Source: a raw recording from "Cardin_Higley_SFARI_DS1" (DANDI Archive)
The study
MeCP2 regulates gene expression; its loss causes Rett syndrome and its excess MECP2 duplication syndrome. Widefield calcium imaging of neocortex in awake, head-fixed mice compares control, MeCP2 knock-down and overexpression animals.

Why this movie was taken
It is one of many recordings for that comparison, not chosen for what it shows. Male mouse 12, CRISPR MeCP2 knock-down; no stimulus listed. Dorsal neocortex, both hemispheres from above. GCaMP brightens with pooled activity of many cells per pixel; the authors corrected for blood flow. Left: fluorescence, fixed contrast. Right: dF/F against each pixel's clip mean, -3.6% (black) to +5.5% (white), smoothed, dim and noisy pixels damped. Midline and rear-vein changes are likely residual blood signal; mottling is noise. 200 frames, 0 to 59.7 s, 0.3 s apart, each averaging 3 raw frames; every 4th image line kept, then interpolated. No motion or bleaching correction was added. Orientation may be rotated or mirrored; scale unknown. Wheel running (2 s means): about 2-18 s (peak 12 cm/s), 26-30 s (slow), 38-44 s (peak 15), 48-52 s. Face movement is highest around 2-8, 26-30, 38-44 and 48-52 s.

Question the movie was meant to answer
Does cortical fluorescence change over the minute, where and when, is it similar in both hemispheres, and does it relate to running or face movement?

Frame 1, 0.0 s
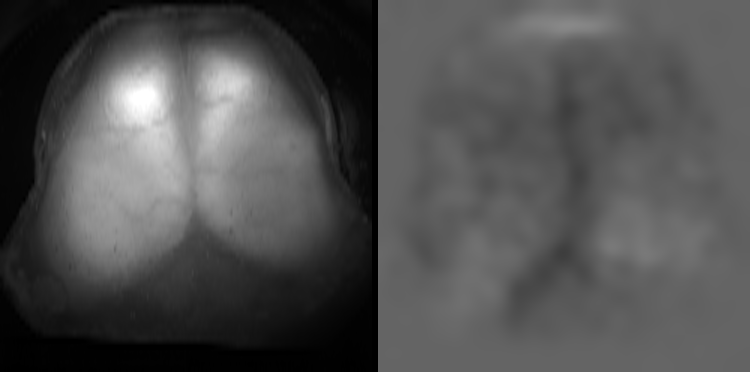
The dorsal neocortex of an awake mouse lies in view from above, its two hemispheres meeting at the midline and parting at the rear, where the large venous sinuses diverge. When cortical neurons fire, calcium enters them and GCaMP brightens, so each pixel pools many cell bodies, dendrites and axons. Frontal motor areas probably lie toward the end with the brightest baseline glow, somatosensory cortex behind and to the side, and visual and retrosplenial cortex toward the rear. That glow reflects indicator expression, illumination and optics as well as activity, so it does not by itself show that frontal neurons are more active.

In other mice, running and facial movement accompany broad rises in cortical activity, driven partly by cholinergic and noradrenergic arousal signals and coordinated across hemispheres by callosal fibres. MeCP2 loss could alter that coupling, but one animal cannot show it.

Now, before the first listed run, the cortex is quiet: most of it sits slightly below its one-minute mean, with noise-level mottling. Posterior cortex is slightly higher, more clearly in the hemisphere with the dimmer frontal patch, perhaps a weak spontaneous visual-area event. The darker midline and rear forks follow the sinuses and probably reflect blood, as may the bright band at the front edge, where movement is another possibility.

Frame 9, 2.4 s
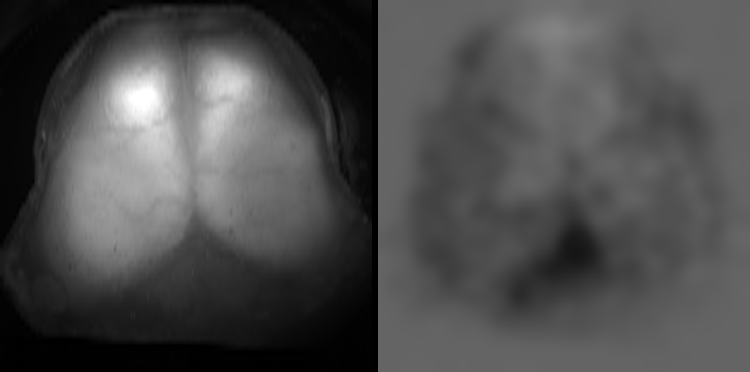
Cortical activity in both hemispheres falls together and then recovers abruptly, close to when running and face movement begin. By 0.9 s nearly the whole dorsal cortex has dropped about 2% below its one-minute mean, and the earlier posterior rise is gone. The dip persists and is deepest at 2.1 s. Probably many neurons fired less together, as in quiet wakefulness, while GCaMP lost its calcium, though residual blood signal could contribute to so uniform a drop.

Between 2.1 and 2.4 s most cortex brightens. Medial frontal cortex, probably secondary motor, rises most completely, to about its mean or just above, followed by medial parietal areas; lateral cortex stays lower on both sides. A 0.3 s rise suits calcium entry driven by motor and arousal input. However, in mice expressing calcium-insensitive GFP, cortex also brightens by about 1% at running onset as vessels narrow (PMC12119086), so blood may supply a part. The 2 s behaviour bins cannot show which came first. The venous confluence stays dark, supporting its reading as a blood signal.

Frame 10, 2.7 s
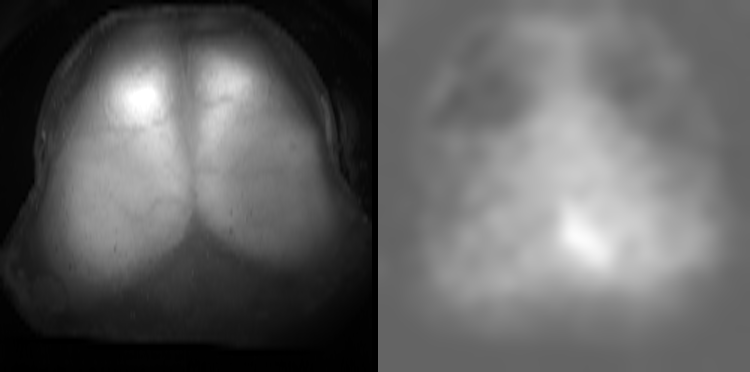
The cortical rise now spreads through both hemispheres and becomes strongest toward the rear, as the first running and facial-movement bout begins. Medial cortex and posterior areas, probably retrosplenial, parietal and visual, climb from below their one-minute means to roughly 2-3% above them within 0.3 s. They end somewhat higher in the hemisphere with the dimmer frontal patch. Anterolateral frontal cortex stays near its mean on both sides, so the recruitment is broad but not uniform. In other mice, locomotion and arousal strengthen visual and retrosplenial activity, which probably contributes here.

The rear midline swings from the darkest site to the brightest, by about 7-8%. The cortical vessels and the cortex-sinus edge stay in place in the raw fluorescence, so a sideways brain shift large enough to cause this is ruled out, although a slight tilt or vertical movement is not. Blood leaving the sinus is likelier: in other mice, large draining veins lose haemoglobin soon after running starts, before blood volume rises in the cortex (PMC11931294). The same loss could add to the surrounding rise, though hemispheres that gain nearly 4% since 2.1 s probably also contain real neuronal calcium entry.

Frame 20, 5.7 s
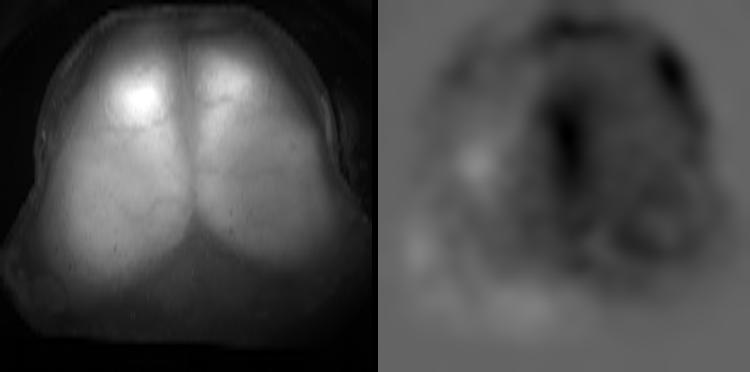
The first cortical response to running is broad but short, and it ends in one abrupt step. From 3.3 to 3.6 s both hemispheres stay about 1-2% above their means, and the frontal patches that lagged catch up partly. By 4.2 s the rise narrows to the frontal midline and matching arcs beside it, probably limb sensorimotor and parietal cortex. Between 4.5 and 4.8 s the hemispheres fall by about 1.5-2% and medial frontal cortex by nearly 5%, although the running and face-movement bout continues, so fluorescence does not simply follow movement.

The drop is lopsided: by 5.1 s the hemisphere with the dimmer frontal patch lies about 2% below its mean and the other about 1%, with a small lateral focus, probably somatosensory, staying 0.5-1% above. The deepest loss runs along the whole midline to the venous confluence, with dark patches at the front and lateral edges. GCaMP6 in cortical neurons needs roughly 0.15-0.5 s to lose half its signal (PMC4177405), so calcium clearance alone hardly explains the size of this step. Blood refilling the sinuses and midline veins probably contributes, perhaps with a slight tilt. I would not read this as one-sided neuronal silencing. By 5.7 s the midline has partly recovered.

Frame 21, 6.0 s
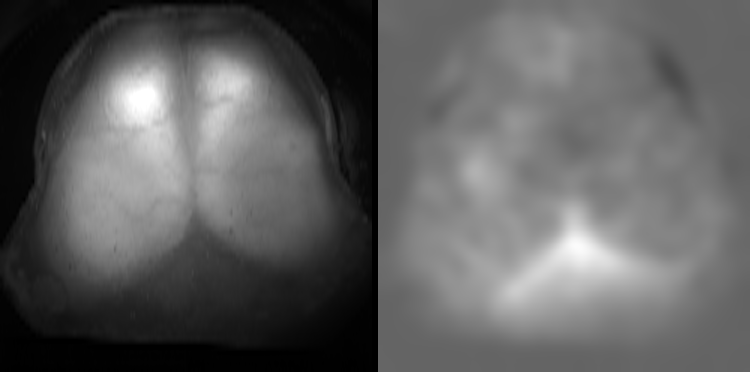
Both hemispheres brighten together within 0.3 s while the mouse runs and moves its face, probably through renewed firing combined with blood leaving the large veins. Cortex in the hemisphere with the dimmer frontal patch climbs from about 1.6% below its mean to 0.9% above, and the other from about 0.6% below to 1.4% above, so the step is about 2-2.5% on both sides and the earlier imbalance nearly disappears.

The venous confluence and the sinuses along both rear cortical borders rise much more, from slightly below their means to as much as about 5% above, and the brightening spills past the cortex. The cortical vessels and borders do not move sideways in the raw fluorescence, so a backward brain displacement does not explain it; a slight tilt remains possible. Emptying of the sinuses would lift their signal and that of the tissue beside them. It would less readily lift lateral cortex on both sides, which favours some neuronal calcium entry.

The lateral focus, probably somatosensory, persists at nearly 3% on one side only, so local activity there remains plausible.

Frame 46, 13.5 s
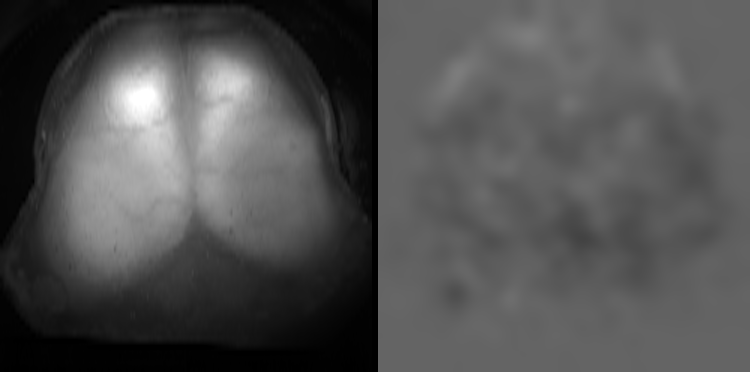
The cortex dips, goes through a second broad, fairly symmetrical rise while the mouse keeps running, then falls back before the run ends. The sinuses brighten weakly again at 6.9 s and are back near their means by 7.2 s. From 7.5 to 8.1 s the hemisphere with the dimmer frontal patch lies about 1% below its mean and the other about 0.4%, with frontal and midline cortex lowest. Through this dip the one-sided lateral focus, probably somatosensory, stays about 1.3% up, so local firing there probably outlasts the general response.

By 9.6 s both hemispheres lie about 1% above their means, and at 11.1 s the rise includes posterior cortex. By 12.0-12.3 s it has shifted forward: medial frontal cortex reaches about 2-3% and matching bands behind it, probably limb sensorimotor areas, about 1.5-2%, with small lateral foci on both sides, while the brightest-baseline frontal patches rise least. This paired, regional pattern suits coordinated neuronal activity.

At 13.2 s the signal drops within one frame, and by 13.5 s most cortex is slightly below its mean. Running continues, but face movement was highest before 8 s, so neither sets cortical fluorescence moment by moment; fluctuating arousal or spontaneous activity probably contributes.

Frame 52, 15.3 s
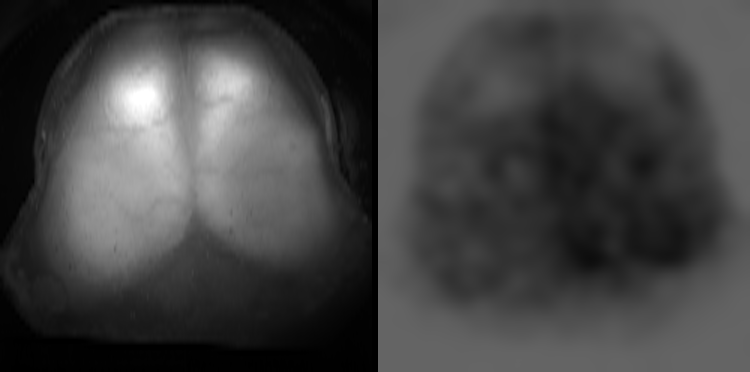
The cortex goes through another brief rise and then slides into a deep trough while the mouse is still running. At 13.8-14.1 s most of both hemispheres sits just under 1% above its mean. The rise is strongest in medial frontal cortex, at about 2%, and in paired areas beside the midline, probably limb sensorimotor, much like the 12.3 s pattern. Such recurrence suits bursts of coordinated firing, although the midline and rear sinuses brighten too, so blood may contribute.

The decline runs over about 1.2 s, starting laterally by 14.4 s and reaching the midline by 14.7 s. By 15.3 s nearly all cortex is below its mean: about 2% in the hemisphere with the dimmer frontal patch, about 1.6% in the other, and about 1% in both frontal patches. Reduced firing with GCaMP losing calcium fits so gradual a fall better than it fitted the step near 5 s. This trough is also far less lopsided; the sides differ mainly in posterior cortex, probably visual. Residual blood absorption may deepen it there and along the dark strip at the anterolateral edge.

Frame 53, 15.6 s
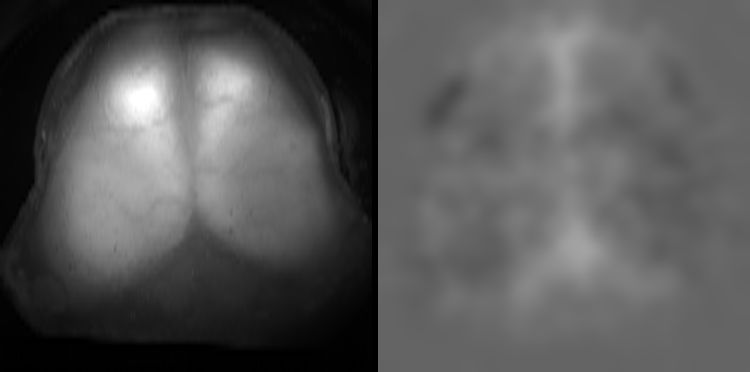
The deep trough ends within 0.3 s on both sides together, probably because many neurons resume firing as blood also leaves the midline veins. Each hemisphere climbs by about 2%, from about 1.6% and 2% below its mean to about 0.3% above, so the recovery is symmetrical. Calcium entry can brighten GCaMP this quickly, and so wide a step in lateral as well as medial cortex suits a general return of arousal drive. However, no paired cortical area stands out as in the 12.3 s rise.

The strongest signal is now at the venous confluence, about 2% above its mean after a 5% swing, with weaker brightening along the rear sinuses and the frontal midline. This again looks like a change of venous blood, which can sweep the sinuses faster than it changes in cortex. The dark strip fades at one anterolateral edge while a darker one appears opposite, which could suggest a slight tilt, but the cortex shows no visible sideways displacement. Venous emptying may therefore inflate the medial part of the recovery, while the lateral part is more likely neuronal.

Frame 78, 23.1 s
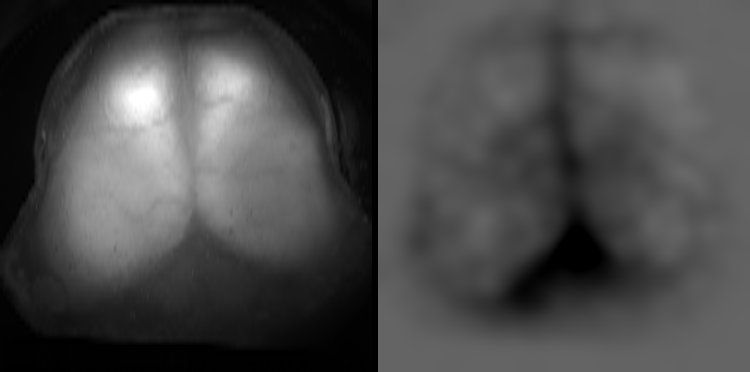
After one more short rise, the cortex falls into its deepest trough so far as running slows and ends near 18 s. At 15.9 s both hemispheres reach about 1% above their means and medial frontal cortex nearly 3%, but by 16.8 s they are slightly below. The trough opens near 17.4 s, while slow running is still listed. At 18.6-19.2 s both hemispheres lie about 2.5% below their means. Medial cortex and matching areas beside the midline, probably limb sensorimotor, fall to about 3% below or beyond the display floor, while the frontal patches and lateral cortex drop less. Those paired areas overlap the ones that rose at 12.3 s and remain low at 20.7 s, so loss of locomotor and arousal drive probably lowers their firing.

The drop is fairly symmetrical. Frontal and lateral cortex dims again at 21.9 s, most cortex returns briefly to its mean at 22.5 s, and by 23.1 s it is again slightly below.

The venous confluence stays at or near the floor from 18.6 s, with a dark midline, apart from a partial lightening at 22.5 s. That suits veins holding more blood at rest, which could also have deepened the medial trough.

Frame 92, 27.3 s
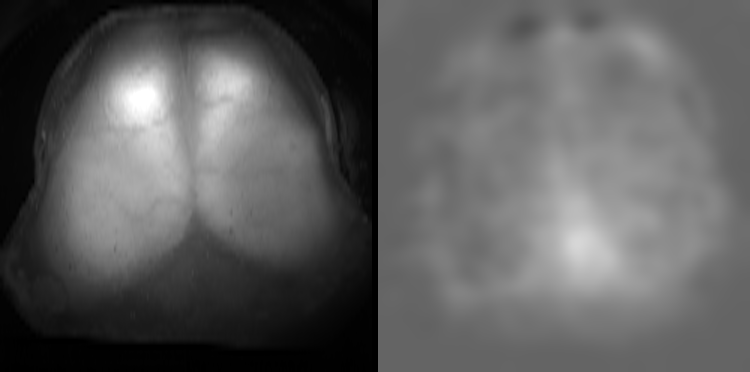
Both hemispheres come out of the quiet trough together as face movement and slow running resume around 26 s, probably because renewed motor and arousal drive brings more neurons into firing. While the mouse is still off the wheel, cortex sinks again to about 1.5% below its mean. At 25.2 s it is lowest in the paired areas beside the midline, probably limb sensorimotor, and in medial frontal cortex, much as at 19.2 s. The recovery is abrupt: between 25.8 and 26.1 s both hemispheres climb from about 1% below to 0.5% above. They settle near their means by 26.7 s, then rise at 27.3 s to about 1%, and to about 2% medially, slightly higher in the hemisphere with the dimmer frontal patch.

At 26.1 s the cortex has already recovered on both sides while the venous confluence and rear sinuses are still about 1.6% below their means, which favours calcium entry over a blood signal. The confluence then rises steadily to about 4% by 27.3 s. In other mice, large draining veins lose blood early in running (PMC11931294), which could do this. Two spots at the front edge darken meanwhile, for which I have no firm explanation.

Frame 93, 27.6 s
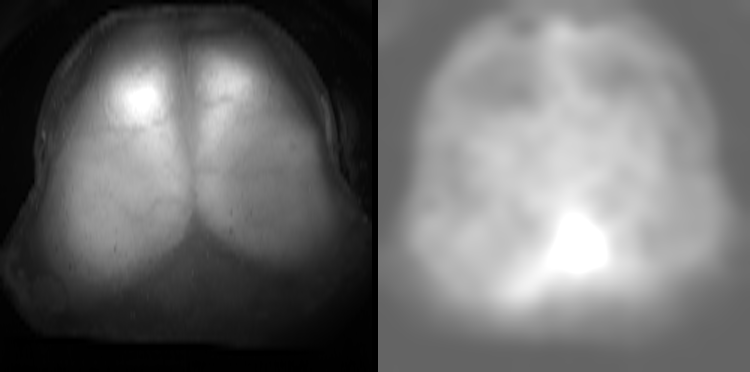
The cortex undergoes its strongest broad rise so far, probably because facial movement and slow running bring motor and arousal drive to many neurons at once. Within 0.3 s most of both hemispheres climbs from about 1% to about 3% above their means. The hemisphere with the brighter frontal patch rises more and erases its lag, so the two sides become fairly similar. Medial and central cortex, probably sensorimotor, parietal and retrosplenial, rise most, while both frontal patches reach only about 2%. Such wide, paired recruitment suits rapid calcium entry.

The venous confluence passes the 5.5% display ceiling, and brightening runs mainly along the rear border of the brighter-patch hemisphere and beyond the cortex. The vessels and cortical borders stay in place, so this pattern follows the sinuses themselves and probably reflects venous blood leaving rather than the brain sliding beneath the skull. Light scattered from the brighter cortex may add to the glow beyond its edge. Together these could raise the posterior and medial signal somewhat, but they explain lateral cortex poorly, where both sides also gain.

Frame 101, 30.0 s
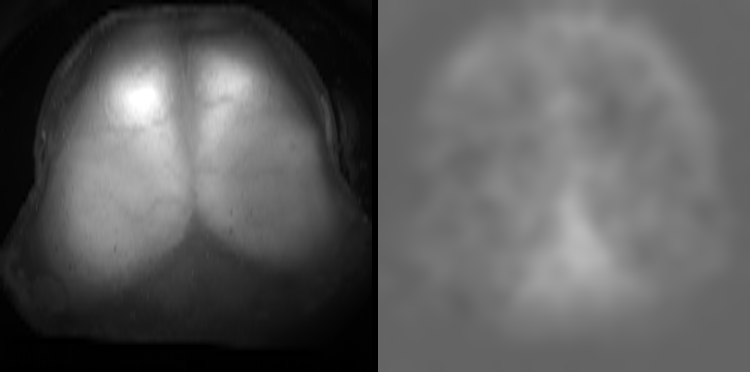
The broad rise peaks and then collapses, leaving a short-lived sensorimotor focus, although face movement and slow running are listed until about 30 s. At 27.9 s most cortex lies about 3-4% above its mean. A focus behind the brighter frontal patch, probably limb somatosensory cortex, reaches nearly 5%. By 28.5 s most cortex has fallen to within about 1% of its mean, but that focus remains at about 2%, with a weaker counterpart in the other hemisphere. This paired, regional remnant suits local firing that outlasts the general arousal-linked burst, probably while GCaMP loses calcium elsewhere.

The collapse is not final: at 28.8-29.1 s both hemispheres rebound to about 1-1.5%, and the focus no longer stands out from its surroundings. Firing may have partly returned, but the venous confluence follows the same course, falling from above 5.5% to near its mean at 28.5 s and climbing to about 4% by 29.1 s. The front edge and anterior midline also darken at 28.5 s. A brief refilling of the midline veins probably sharpens the dip. By 30.0 s both hemispheres are similar, slightly under 1% above their means, and the rear midline remains nearly 3% up.

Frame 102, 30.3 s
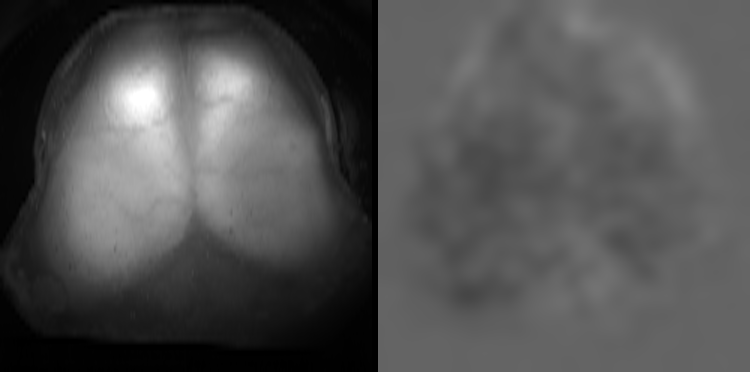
Both hemispheres drop slightly below their one-minute means as the listed running and face-movement bout ends, probably because motor and arousal drive weakens and fewer neurons fire together. Within 0.3 s, most cortex goes from just under 1% above its mean to about 0.2-0.7% below. Areas behind the brighter frontal patch, probably somatosensory, and that hemisphere's rear corner fall lowest. No clear paired focus remains, so the loss looks general rather than confined to one functional area.

The venous confluence and rear midline fall more, from nearly 3% above to near their means, which probably reflects veins refilling as movement stops. One anterolateral edge stays slightly bright, and the front edge shows a small bright-dark pair across the midline, but the cortex itself does not shift visibly. GCaMP losing calcium could explain a fall of about 1% in this time, with returning blood adding to it, especially near the midline. The 2 s behaviour bins cannot time the link to movement more closely.

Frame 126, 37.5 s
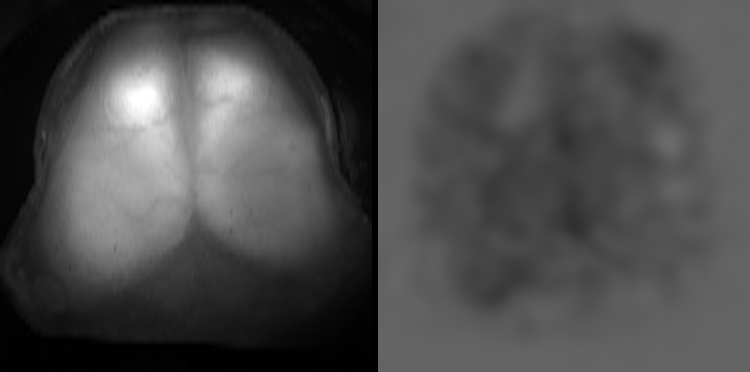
The cortex stays in a low-activity state through this listed rest period, with regional fluctuations but no broad activation. By 31.5 s both hemispheres sit about 1% below their means, slightly lower on the brighter-patch side. By 32.7 s paired areas beside the midline, probably limb sensorimotor, lie about 1.5% below, while both frontal patches stay near their means. This repeats the 19.2 s pattern less deeply, supporting reduced locomotor and arousal drive to those areas.

At 35.1 s matching anterolateral bands, perhaps orofacial sensorimotor cortex, reach their means or slightly above while medial areas remain low. That symmetry suggests spontaneous coordinated firing, even at rest. By 37.5 s both anterolateral frontal areas have dimmed and most cortex is about 1% low; only a small lateral focus in the dimmer-patch hemisphere rises slightly above its mean, too weak to interpret confidently.

The venous confluence darkens to about 2.5% below its mean, lightens at 33.9 s, darkens again, then fades. Slow changes in venous blood at rest probably explain this and may deepen the medial dip.

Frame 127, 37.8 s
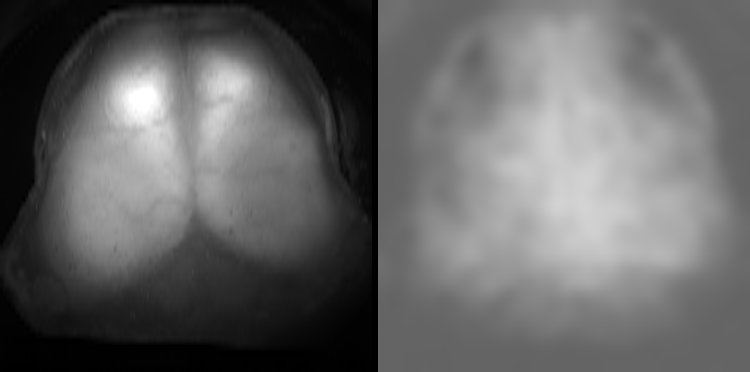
Both hemispheres switch together from rest to broad activation just before the listed 38-44 s bout, the fastest running of the clip. Within 0.3 s most cortex goes from about 1% below its mean to 2-3% above it. Medial frontal cortex and areas beside the midline, probably limb sensorimotor, parietal and retrosplenial, reach about 3-3.5%. Posterior cortex rises somewhat more in the dimmer-patch hemisphere. Anterolateral frontal areas climb by about 2% on both sides but, from a low start, reach only about 0.7%.

This closely repeats the pattern at 2.7 s, which suggests a reproducible movement-onset response, probably motor and arousal drive bringing many neurons into firing at once. The 2 s behaviour bins cannot show whether cortex leads the movement.

The venous confluence also climbs to nearly 4%, little more than adjacent cortex, so the rise is not mainly a sinus signal. Brightening beyond the rear cortex and thin bright rims along both anterolateral edges probably come from scattered light, with some loss of venous blood at the onset of movement.

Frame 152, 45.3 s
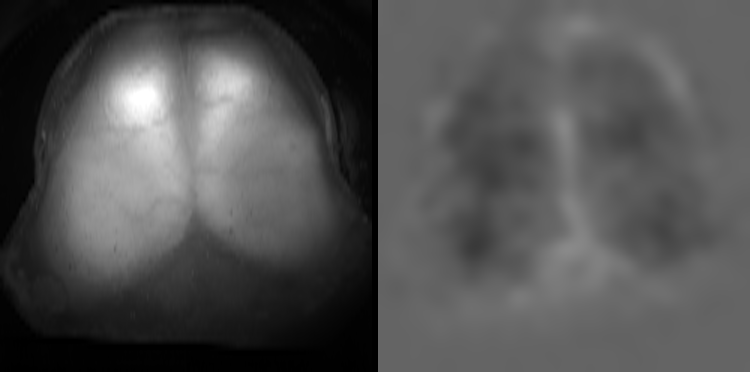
Both hemispheres stay active through most of the fastest run, then quieten together as it ends. From 38.1 to 42.9 s most cortex is about 2-3% above its mean, while both frontal patches lie lower, so strong running and face movement probably keep motor and arousal drive high. Unlike in the earlier bouts, activation lasts nearly as long as the movement.

At 39.0-40.2 s a focus behind the brighter frontal patch reaches about 4%, with a broader, weaker counterpart opposite. It resembles the 27.9 s focus, supporting recurrent limb somatosensory recruitment.

The venous confluence first reaches the display ceiling at 38.7 s and stays beyond it from 39.6 to 43.2 s, with bright midline and anterolateral rims on both sides. The cortex does not move visibly, so sustained venous blood loss with imperfect blood correction suits this better than displacement. In other mice, veins in the overlying meninges lose blood when running starts and do not rise above baseline during the response (PMC11931294).

Cortex falls steeply from 43.2 s, reaches its mean by 44.1 s, and by 45.3 s is about 0.5% below, with paired posterolateral areas, probably visual, lowest at about 1-1.5%. The confluence is still 1% up, so cortex and vessel signals separate, which favours a real drop in firing.

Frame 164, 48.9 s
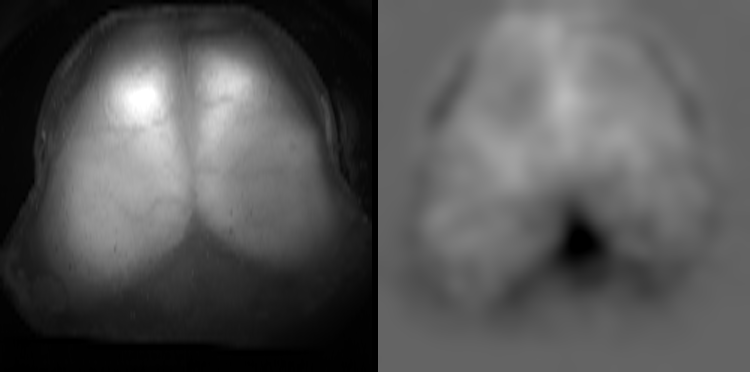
Both hemispheres switch from rest to activation as the last listed running and face-movement bout begins near 48 s, but this rise starts at the front and does not hold at the rear. The cortex first stays quiet: from 45.9 to 47.7 s paired areas beside the midline, probably limb sensorimotor, lie about 1-1.5% below their means, apart from a brief lift at 46.8 s. Those areas were also low at 19.2 and 32.7 s, supporting reduced locomotor and arousal drive.

By 48.3 s most cortex has climbed to about 1% above its mean and medial frontal cortex, probably secondary motor, to about 2%, reaching nearly 3% at 48.6 s. By 48.9 s the hemispheres have lost about half of that gain. Matching bands behind the frontal patches stay 1.5-2% up, so regional firing probably underlies them, while retrosplenial and posterior cortex sink back towards their means.

The venous confluence darkens in steps from 48.3 s and plunges below the display floor at 48.9 s, unlike at 2.7 and 37.8 s, so the frontal and sensorimotor response does not depend on sinus brightening. Blood filling the sinus probably explains the plunge and may pull down the cortex beside it; both anterolateral edges also darken.

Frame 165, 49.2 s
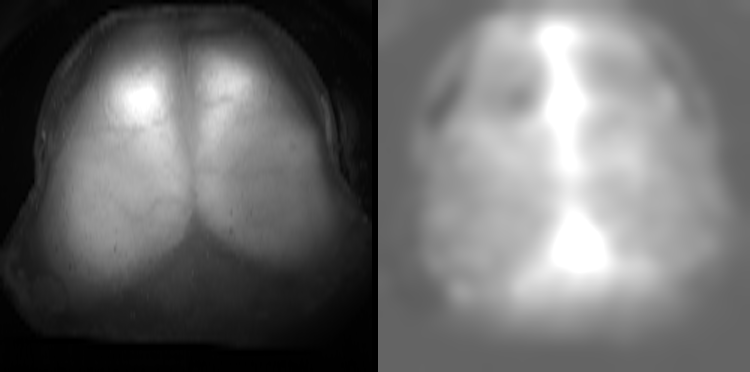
The large venous sinuses probably empty abruptly as the mouse moves, while the cortex on both sides becomes more active. Within 0.3 s the venous confluence swings from below the display floor to above its ceiling, more than 9%, and the midline along the sagittal sinus saturates almost to the front. The cortical vessels and the sinus edges stay in place in the raw fluorescence, where a sideways shift able to cause this would be obvious, so displacement of that kind is not the cause; a tilt or vertical movement remains possible. Slow arterial dilation cannot act this fast either. In other mice, the large draining veins lose haemoglobin rapidly once running starts, probably by narrowing (PMC11931294), which could act here after the sinus had briefly filled.

Away from the midline, most cortex climbs from under 1% to 2-3% above its mean, similarly in both hemispheres. Paired areas beside the midline, probably limb sensorimotor, rise most, while both frontal patches stay lower. Frontal and sensorimotor cortex was already up while the confluence was dark, so some neuronal recruitment is likely, but the loss of blood probably inflates this added step, especially medially and at the rear.

